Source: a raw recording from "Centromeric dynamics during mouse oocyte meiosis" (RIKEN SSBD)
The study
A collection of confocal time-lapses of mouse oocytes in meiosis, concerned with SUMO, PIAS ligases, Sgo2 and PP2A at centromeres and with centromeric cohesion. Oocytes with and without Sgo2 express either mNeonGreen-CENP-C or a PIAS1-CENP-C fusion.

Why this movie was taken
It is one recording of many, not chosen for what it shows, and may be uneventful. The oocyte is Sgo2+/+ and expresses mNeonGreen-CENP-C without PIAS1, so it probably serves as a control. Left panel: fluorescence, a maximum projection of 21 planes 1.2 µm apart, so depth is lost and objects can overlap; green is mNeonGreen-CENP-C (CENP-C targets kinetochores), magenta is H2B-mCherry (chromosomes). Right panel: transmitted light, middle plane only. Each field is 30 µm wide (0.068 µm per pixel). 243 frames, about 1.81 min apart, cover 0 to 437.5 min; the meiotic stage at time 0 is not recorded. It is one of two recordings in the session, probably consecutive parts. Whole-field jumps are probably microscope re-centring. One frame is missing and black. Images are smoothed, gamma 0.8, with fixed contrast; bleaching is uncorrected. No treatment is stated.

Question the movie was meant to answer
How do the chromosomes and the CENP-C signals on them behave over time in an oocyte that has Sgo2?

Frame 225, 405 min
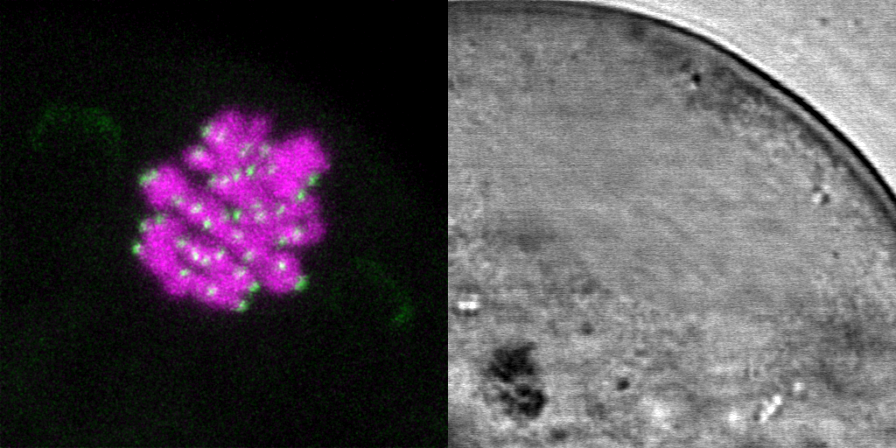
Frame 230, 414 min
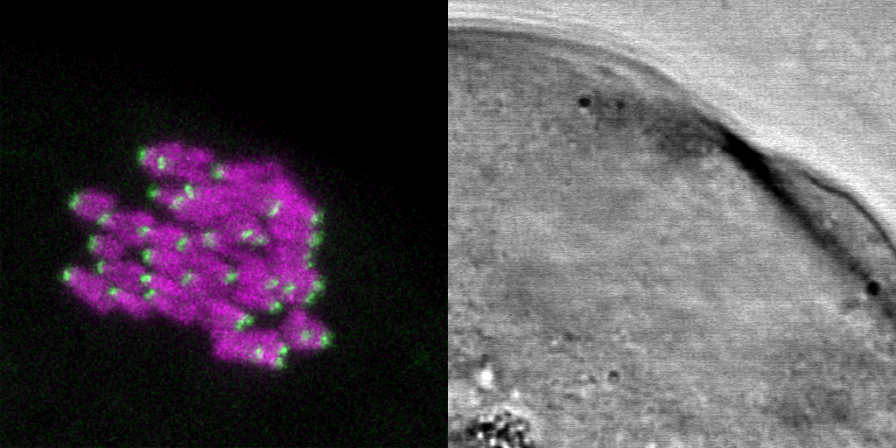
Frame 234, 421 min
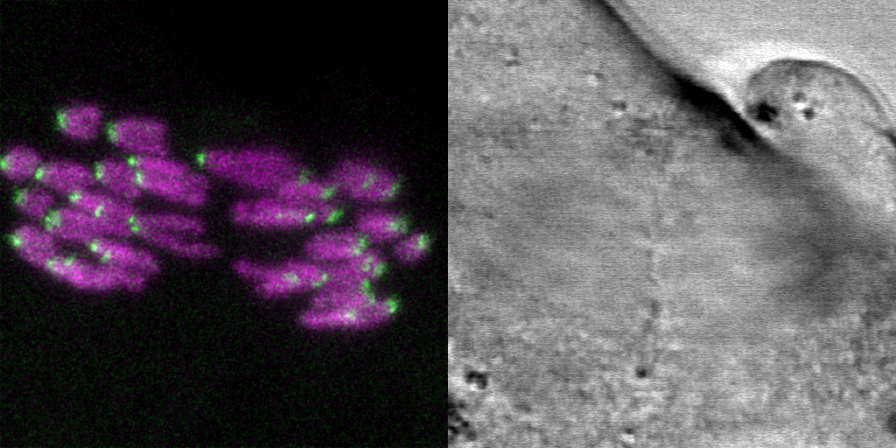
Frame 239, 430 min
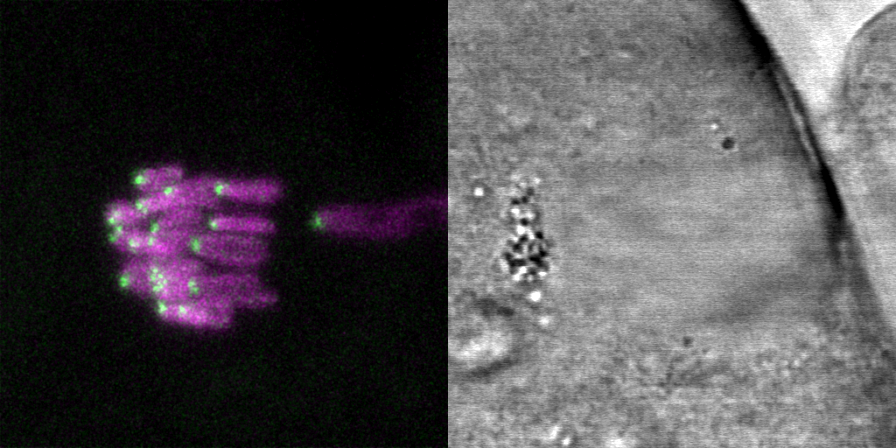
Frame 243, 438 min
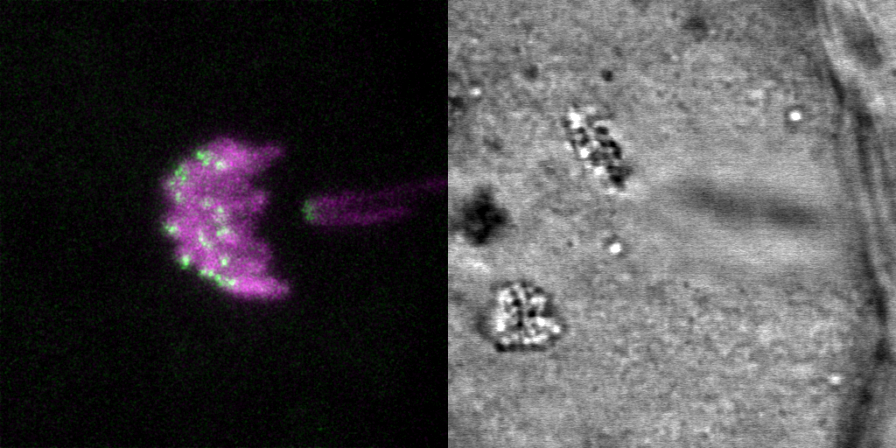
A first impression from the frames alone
One probable bivalent stays linked through anaphase I, stretches, and later shows two parallel H2B strands. Seen: while the other chromosomes separate, one body keeps CENP-C at both ends. The ends move from about 6 to over 10 µm apart by 428 min with dim H2B continuous between them. At 438 min its inner CENP-C focus still trails the retained set by about 10 µm and its H2B runs as two near-parallel strands that leave the field. Known: cutting arm cohesin should release both sister arms and homologues. Inference: if the two strands are released sister arms, cohesin has been at least partly removed while something still joins the homologues, which would favour DNA entanglement or an unresolved recombination link over uncut cohesin. It may also be a merotelic chromosome or overlapping chromosomes. It matters because this Sgo2+/+ oocyte probably serves as a control.

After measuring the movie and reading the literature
One chromosome pair stays tethered during egg division
In the one normal-genotype mouse egg whose division could be watched, one chromosome pair probably failed to come apart with the others, and in the last two frames one of its two visible DNA arms ended while the other thinned and ran on towards the polar body.

The tests that would settle this, the original z-stack and a cohesin or bridge stain, could not be run. No second Sgo2+/+ anaphase was available. Everything below concerns one body in one oocyte.

When homologous chromosomes part in the first meiotic division, cohesin along their arms must be cut so that crossovers can slip apart. Here most pairs part between about frames 230 and 235. One body does not. A CENP-C focus leads it toward the retained pole, and its H2B runs without a gap into the outgoing set. Its focus falls to 15.8 µm behind the leading retained kinetochores, then closes to 9.3 µm. It holds the H2B of about 1.8-2.6 dyads at frames 237-238, but by frame 243 about 1.2 dyads and a faint thread. This fits a homologue pair being drawn apart better than one lagging dyad, though dyad masses vary twofold and two overlapping dyads would weigh the same.

The reader's two parallel strands are real, but ordinary retained dyads show paired arms at similar spacing. Nor do both leave the field. In frames 242 and 243 the lower strand fades to background by 8 µm while the upper remains 13-20 standard deviations above it. In frames 239 and 241 no such end is shown. The simplest inference is that one sister arm came free late while the other stayed under tension. Projection could have merged separate chromosomes; it is less likely to make one strand stop, unless that strand leaves the stack or thins below detection. The free arm's length of about 7 µm leaves that open.

The reader argued that separated arms favour DNA entanglement over uncut cohesin. They do not. Beyond a crossover there are two sister pairs, and cohesin left on just one would tether one arm and free the other. A catenane or unresolved recombination link would look the same. The cause is untested.

Among four Sgo2-/- anaphases, one shows a clear late link that breaks by frame 254, one a possible link, two none, and none the one-arm tether. No rate or effect of Sgo2 can be drawn.

Lagging at anaphase I is known: a preprint reports it in 15.1% of young adult and 92.2% of juvenile mouse oocytes and relieves it by weakening cohesion or raising separase. The age of this mouse is not recorded. A hybrid-mouse study sees it with over-protected cohesin. The source paper was not found. What may be new is only the arm-by-arm release.

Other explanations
1) Within the tethered-bivalent reading, the tether is DNA entanglement or an unresolved recombination link (about 35%) rather than residual distal cohesin (about 65%). For: a thin persistent strand after proximal arms have opened. Against: no marker; cohesin gives the same geometry; published lagging is relieved by weakening REC8 or raising separase. Neither was tested here.
2) A merotelic or weakly attached single dyad with no homologue link, about 10%. For: partner focus not identified; mass within 7 µm at frame 243 is close to one dyad. Against: mass of about 1.8-2.6 dyads at 237-238 and an arm, not the kinetochore, drawn outward beyond 9 µm.
3) Two separate dyads overlapping in projection, about 15%. For: no z data; mass of about two dyads fits. Against: one continuous body over 12 frames and several re-centrings, and a single thin strand remains once the outer set has left.
4) Photodamage or CENP-C over-expression as the reason for lagging: not testable, no unimaged or uninjected oocyte.
5) Duplication or display saturation: excluded.

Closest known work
Nearest, PMC13192740 (opened, passages read; preprint): lagging at anaphase I in 92.2% of juvenile and 15.1% of young adult mouse oocytes, reduced by Rec8 heterozygosity, REC8 degradation or AA-separase. Same: lagging at anaphase I in oocytes of normal genotype. Differs: scored per oocyte; the passages read do not describe one arm free and one tethered. Left as new: only that arm-level detail.
PMC12871464 (opened in part): hybrid oocytes with SGO2 on arms over-protect cohesin, leaving chromosomes trapped between egg and polar body. Same: late homologue separation. Differs: hybrid, severe.
PMC3220673 (opened in part): checkpoint and a single bivalent; not this event.
PMC6680117 (abstract only): fewer than 1% of chromosomes lag at anaphase II. Differs: meiosis II.
PMC6226235 (abstract only): recombination-derived ultrafine bridges. Differs: sister-chromatid bridges, not oocyte homologues.

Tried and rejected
CENP-C spot counts at low threshold were too noisy to count 20 dyads per side, so the 19 used for mean dyad mass is assumed. Overlap in the projection makes that mean an underestimate. The frame 236 mass value is invalid because the retained set merged with the body at that threshold. Body width hit its window limit. Ridge straightening jumped at 7.3 µm in frame 243, so strand ends were read from unstraightened data. The automatic two-strand split fails in parts of 239-240, with valley ratio near 1. The bivalent could not be traced back into metaphase. Transmitted light did not place the tether relative to the furrow. One isolated dyad on the outer side gave only 190-262k, so dyad masses vary about twofold.

